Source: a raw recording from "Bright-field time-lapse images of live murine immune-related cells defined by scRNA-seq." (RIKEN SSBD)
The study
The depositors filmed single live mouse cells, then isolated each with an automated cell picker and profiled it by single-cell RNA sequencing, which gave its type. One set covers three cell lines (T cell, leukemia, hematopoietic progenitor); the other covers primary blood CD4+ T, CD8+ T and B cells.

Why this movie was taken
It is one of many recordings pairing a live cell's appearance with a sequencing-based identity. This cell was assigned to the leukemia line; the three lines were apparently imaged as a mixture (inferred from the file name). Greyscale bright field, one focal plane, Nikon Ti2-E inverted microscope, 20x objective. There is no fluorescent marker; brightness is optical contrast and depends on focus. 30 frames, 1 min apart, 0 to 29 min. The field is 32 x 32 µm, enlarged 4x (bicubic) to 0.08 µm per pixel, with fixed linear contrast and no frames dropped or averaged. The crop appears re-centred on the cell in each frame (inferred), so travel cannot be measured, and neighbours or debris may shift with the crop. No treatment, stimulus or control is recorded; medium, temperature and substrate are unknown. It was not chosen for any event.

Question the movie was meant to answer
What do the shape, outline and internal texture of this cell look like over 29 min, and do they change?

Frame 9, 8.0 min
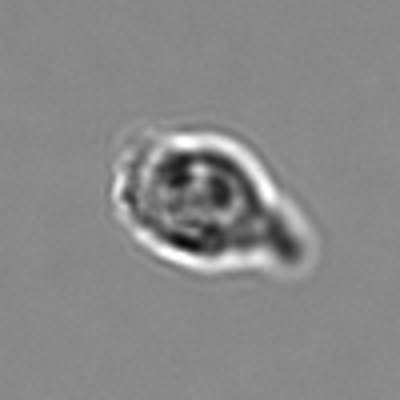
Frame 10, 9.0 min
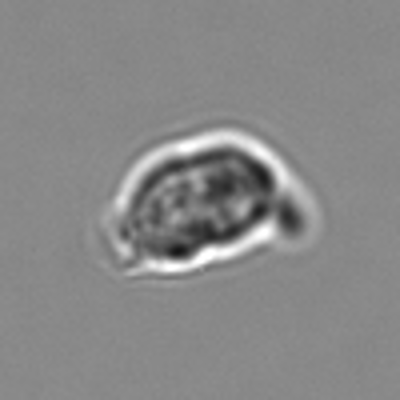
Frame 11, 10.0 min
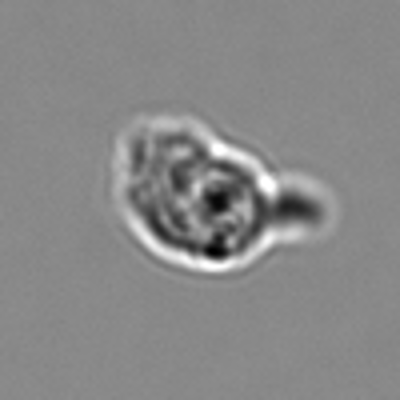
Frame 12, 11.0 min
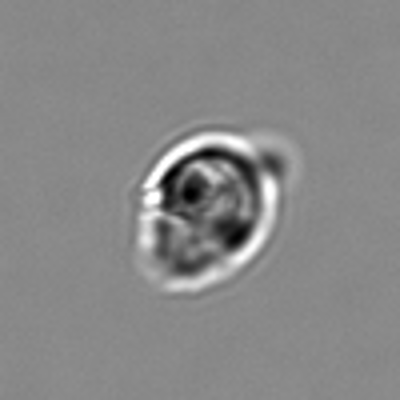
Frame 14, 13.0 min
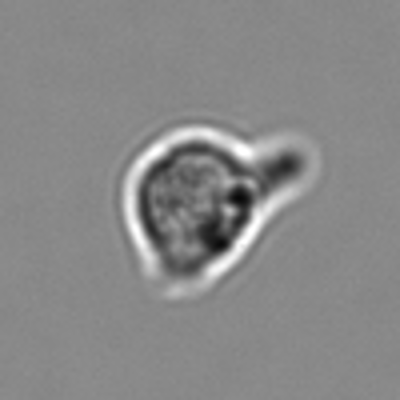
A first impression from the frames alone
The cell pivots around a held tail, and its fast run begins only after the tail moves. Seen: from 8 to 13 min the tail tip stays within about 2-3 µm while the front is rebuilt several times. At 10-11 min the body swings almost 6 µm around the tip. The tip starts to follow at 14-15 min, and the sustained run of about 9 µm per minute comes next. Established: rear de-adhesion can limit leukocyte speed. Inference: the stall may be a tether and not a lack of protrusion, which would make the slow and fast phases one motile state with the tail attached or free. The tail is often blurred, so a fine strand rather than the knob itself may be the attachment.

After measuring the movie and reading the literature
Cell swings around its held tail, then runs
For about four minutes one mouse leukemia cell kept the tip of its tail almost still while its body pulled back and swung to a new heading, and it then crawled away with tail and body moving off together.

What could not be tested comes first: contact with the dish was not imaged, integrins were not blocked, and sampling was once a minute. Attachment and cause are therefore inferences, drawn from one event in one cell. In 1 of 2 slow spells the tail tip was pinned, and only 1 of 2 fast bursts was preceded by clear tail movement.

The movie shows a tailed, crawling mouse leukemia cell. The record says travel cannot be measured because the crop follows the cell, but the background texture gives it back: every half-frame match over 5-16 min agreed exactly with the full-frame one, and a debris speck stays put to within a pixel. Re-centring would hide a fixed tip, not create one.

The described pivot is real. From 9 to 13 min the tail tip stays within 1.2 µm, moving 0.3-0.6 µm in each of 4 steps. At 10-11 min the body shifts 5.9 µm and the tail axis turns about 43°, yet the tip moves 0.6 µm. The tip moved less than any other sampled point along the cell axis. The cell then runs at about 9 µm per minute for about 100 µm.

The stated order is not shown. Body and tip start in the same minute (3.8 and 2.7 µm), with the best correlation at no delay. An earlier burst at 5-6 min began from a nearly still tip. The first slow spell, at 1-5 min, had no pinned tip: 0 of 4 steps were as small.

A still point under a swinging body makes rear attachment or high rear drag likely (about 0.7). Whether it held the cell back is undecided. For a tether, shape change with translation removed is similar in stall and run (p = 0.52), and the body extends from the tip and then drops back toward it. Against, no stretch of the tail is detectable (p = 0.16), there is no lead of tail over body, and withdrawal and re-aiming of the front could slow the cell by themselves. No strand or residue is visible at the site in the one usable frame.

None of the five other movies opened contains a tailed, travelling cell, so recurrence is untested.

The phenomenon is known in kind. One T-cell study already sorts polarised cells moving around a fixed contact point into a class called tethers (PMC3428288), and rear detachment is known to limit lymphocyte speed (PMC2994845). What remains new is one spontaneous switch from pinned turning to running, with the tail tip as the still point.

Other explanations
1. Turn or loss of polarity with a passive, unattached rear (about 0.25 alone). For: body withdrawal, changing front directions, no detectable tail stretch. Against: an unattached knob would be expected to shift as the body swings 5.9 µm, but moved 0.6 µm; shape-change rate is not lower in the stall.
2. Loaded tether whose release sets the speed, the first reader's version (about 0.3, overlapping the best explanation). For: fixed pivot then run, unreduced shape change, body extension then return at 10-11 min. Against: simultaneous onset, no detectable stretch, 5->6 min burst from a nearly still tip.
3. Crop, stage or registration artefact (<0.02). Against: half-frame agreement, debris speck, near-zero drift in other3.
4. Focus artefact displacing the tip (<0.05). Against: knob contrast and gradient alike in stall and run (95 vs 91; 41.3 vs 40.4). The knob is blurred throughout, so its height is unknown.
5. Knob caught on fixed debris (about 0.05). Against: nothing visible at the site after departure in one usable frame; sub-resolution material not excluded.

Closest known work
Nearest, opened: PMC3428288 (passages read): human T cells on ICAM-1. Its Methods classify polarised cells that 'moved around a fixed contact point' as 'tethers', separate from 'polarized motile' and 'arrests'. Same: the phenomenon. Differs: used to exclude cells; in the passages read it does not follow a cell from tether to run, nor name the tail tip as the fixed point. That switch, in one cell, is all that is left as new.
PMC2994845 (passages read): calpain block leaves T-cell rears attached, elongates cells and cuts speed from 17.4 to 4.1 µm/min; release follows tension. Same: rear attachment limits speed. Differs: perturbation, with an elongation not detectable here; control cells carry a detached, upward-projecting uropod.
PMC10431918 (passages read): CD31-dependent detachment of a trapped neutrophil uropod, elongating before release. Differs: extravasation.
PMC9763939 (passages read): leukemic B cells with uropods migrating in confinement; ROCK inhibition gives elongated adherent cells, likely rear de-adhesion defects. No pivoting in the passages read.
PMC3808352, PMC9630475, PMC13694715: abstracts only; uropod retraction or de-adhesion in neutrophils/leukocytes.

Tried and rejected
Drift, cropping or enlargement as the cause: rejected. Frames were not averaged, projected or dropped; the crop's re-centring would hide, not create, a fixed tip, and registration undoes it with exact half-frame agreement.
Tail moving before body: no lead at +1 or -1 min.
Tail stretch before release: not detected, p = 0.16.
Reduced front activity as cause: raw newly covered area is lower in the stall (16-49 against 52-105 µm²/min), but the difference vanishes when translation is removed (p = 0.52), so I dropped that argument against a tether.
Rigid pivot: rejected, the body shortens.
Residue at the hold site: none in a single usable frame.
Automatic tip detection failed at 11 min; that tip was seeded by eye from the stabilised view and refined.
Literature searches for a wind-vane rear or rear-anchored turning gave no closer match.

